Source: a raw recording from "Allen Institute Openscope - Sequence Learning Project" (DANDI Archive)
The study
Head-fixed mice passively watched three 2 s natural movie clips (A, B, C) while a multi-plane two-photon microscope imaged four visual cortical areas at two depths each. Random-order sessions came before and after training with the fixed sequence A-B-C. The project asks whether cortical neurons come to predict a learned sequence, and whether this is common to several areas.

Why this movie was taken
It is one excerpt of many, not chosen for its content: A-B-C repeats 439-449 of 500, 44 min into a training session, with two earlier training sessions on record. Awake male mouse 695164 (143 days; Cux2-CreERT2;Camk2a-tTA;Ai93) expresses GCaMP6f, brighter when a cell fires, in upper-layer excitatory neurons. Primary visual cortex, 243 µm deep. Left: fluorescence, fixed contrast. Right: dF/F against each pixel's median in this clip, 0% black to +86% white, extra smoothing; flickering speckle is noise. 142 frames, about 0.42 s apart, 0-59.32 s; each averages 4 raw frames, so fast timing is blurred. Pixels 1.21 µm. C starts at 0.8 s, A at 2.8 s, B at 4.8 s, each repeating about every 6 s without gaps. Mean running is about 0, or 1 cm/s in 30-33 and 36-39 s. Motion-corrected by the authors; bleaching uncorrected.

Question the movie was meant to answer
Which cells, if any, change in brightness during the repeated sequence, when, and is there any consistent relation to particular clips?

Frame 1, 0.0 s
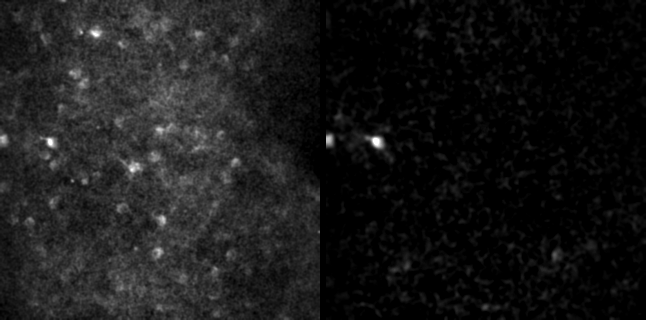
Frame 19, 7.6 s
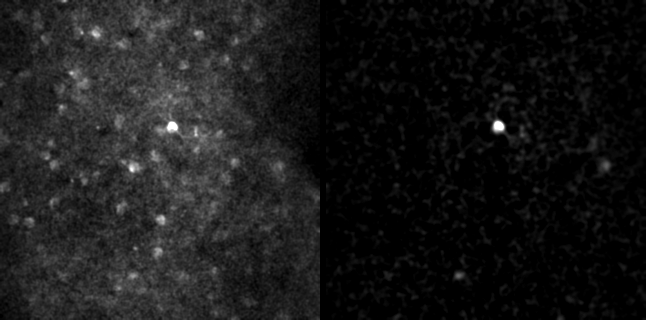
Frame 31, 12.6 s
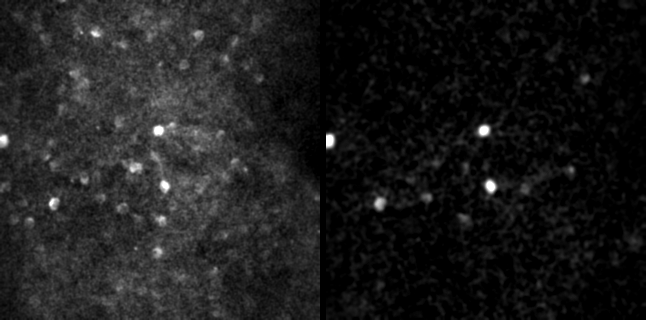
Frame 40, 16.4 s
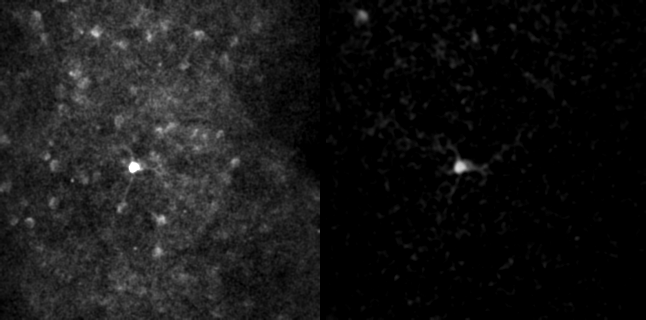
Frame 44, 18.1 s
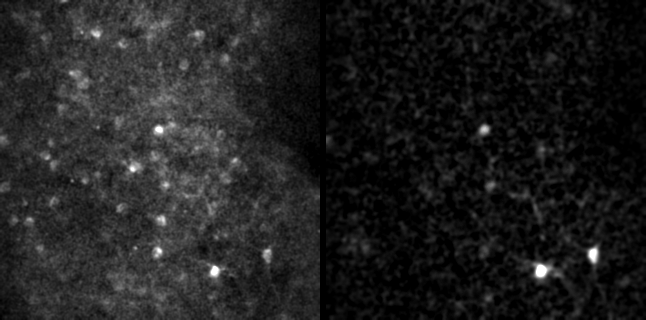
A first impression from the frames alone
The field-wide signal follows the sequence more reliably than single cells, highest in B with a recurrent trough late in A. Seen: the earlier measurement found the diffuse signal 0.3-4.4% higher in B than in the following C and A in all ten repeats. The dF/F floor is also conspicuously dark late in A at 16.4, 28.6, 34.5, 40.4 and 52.2 s, and raised in B at 18.1, 30.3, 53.9 and 54.3 s. Late C is sometimes dark too. Inference: summed axonal and dendritic activity may carry a stable clip signal while somatic members change. An unsettled rival is light from the display entering the detector, which would also repeat with each clip. Proportional dimming of resting somata argues against a purely additive leak but does not exclude it.

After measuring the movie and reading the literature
Visual cortex's background glow tracks which clip plays
In one mouse's primary visual cortex the diffuse glow between cell bodies dipped by about 2% late in clip A in 10 of 10 repeats and rose by about the same in clip B; measurements suggest this comes mainly from brain tissue rather than stray screen light, though stray light dominates another movie of the same dataset.

The decisive tests, laser-off frames and the clips' own luminance, are not available, so the source of this signal is inferred.

Seen: the diffuse glow between cell bodies sinks through clip A to about 1.8% below baseline in 10 of 10 repeats and rises about 2% above it during B. B is the brightest clip in 8 of 9 complete cycles, not in every repeat as first written. In the same mouse four days earlier the trough recurs in 10 of 10 repeats, but B is top in only 5 of 9 cycles. Another V1 mouse has 9 of 10 troughs with C brightest; an AM field shows almost nothing.

The first reader's light-leak worry was justified for the dataset. A dim LM movie has a clip signal of about plus or minus 4% that is equal in dim and bright pixels, 43 to 45 counts everywhere, and flat in grey: the mark of stray screen light. Its time course resembles the main movie's (r=0.77). In the main movie, however, the same step grows from 30 counts in dim to 72 in bright neuropil, ratio 2.42 [2.04-2.94] against 1.05 [0.96-1.13]. The additive share is 0.15 [-0.07, 0.39], and an injected purely proportional signal returns 0.16, a fully uniform one 0.96. The signal is therefore mainly fluorescence from tissue; a leak up to about a quarter is not excluded.

Against a simple sensory story: the tissue part lags the inferred brightness by only 0.12 s [0.00-0.18], short for GCaMP6f although frames last 0.42 s. In the same mouse's random-order session it does not follow that brightness at all (slope -0.00 [-0.26, 0.22]). Templates of the total signal do predict that session (r=0.25 and 0.39), but for tissue alone only the replicate's template succeeds (r=0.31); the main movie's reaches p=0.08. A weak uniform component shared between movies is also present. The clip signal thus need not depend on learned order, but an order effect is not excluded.

'More reliable than single cells' holds here: field 0.61, none of 84 cells above it. Cell-sized neuropil patches drop to 0.27, so averaging explains much of it, and the main movie misses significance against phase-randomised surrogates (p=0.090). More reliable neuropil than somata is already reported for gratings in mouse V1 (PMC5519560). What remains new is this natural-clip case and the warning, from one of six movies, that dF/F in this dataset can carry screen light.

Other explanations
1. Display light leak as the main cause, about 10%. For: same shape, near-zero lag, a true leak of the same direction in the dataset, a weak uniform component here. Against: brightness scaling 2.42 vs 1.05 and the injection test. The dark vessel edge moves 0.44-0.49 of the field mean versus 1.34 in bright neuropil, but it is clipped at the display floor and contains scattered tissue light, so it is not a clean zero.
2. Order-dependent or learned component, about 8%. Total-signal templates predict the pre-training random-order movie (r=0.25 and 0.39, 0 of 500), also after the leak template is removed (partial r 0.21 and 0.39). Yet B is not highest there, and the main tissue template alone misses significance (p=0.08), so an added order effect cannot be excluded.
3. Motion or focus, about 2%: in-plane shifts unrelated; clip-locked z drift untested.
4. Haemodynamics, pupil or arousal, about 3%: lag short for blood flow; no pupil data.
5. Spread from active somata, about 2% as main cause: neuropil and soma mean correlate 0.80 after 0.7 subtraction, so a contribution is likely.

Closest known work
Nearest: PMC5519560 (opened). Mouse V1 L2/3 neuropil responses to moving gratings are more reliable than neighbouring somata; the authors say this may be thought largely expected from aggregation. Same: neuropil above somata in awake V1. Left as new: only the case of short natural clips with a late-A trough, and the leak-versus-tissue separation.
PMC12893793 (opened): V1 populations carry mean luminance, also with natural movies, bidirectionally across cells. Differs: scotopic versus photopic levels, cells not neuropil.
PMC8397750 (opened): single V1 neurons are unstable to repeated movies while a one-dimensional population representation is stable; it used a light blocker against monitor light. Differs: cells, weeks.
PMC10849505 (opened): multi-day grating sequence learning in V1 with luminance-matched stimuli. Differs: cells, sequence effects.

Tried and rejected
- Circular-shift null on ordered movies: useless, as shifts keep the 6 s period; label permutation and cross-movie prediction used instead.
- Dark vessel as a zero-signal control: clipped, and it also shows non-clip fluctuations (0.44).
- Reproducible local response map as proof of a neural source: split-half r 0.42, cross-session 0.49, but static tissue differences missed by the linear brightness fit could give this; the random-order movie gives 0.00.
- B highest as a general rule: fails in the other V1 mouse, AM and random order.
- 'A small leak of about 5 counts is established': withdrawn to possible, since a pure tissue signal already returns an apparent additive share of 0.16.
- Excerpting and processing: averaging 4 raw frames blurs timing and limits the lag estimate; per-pixel dF/F was not used; a one-minute excerpt gives 9-10 repeats, so stability over the session is untested. Display clipping affects 0.55% of neuropil samples, and clipped pixels were left out of checks.

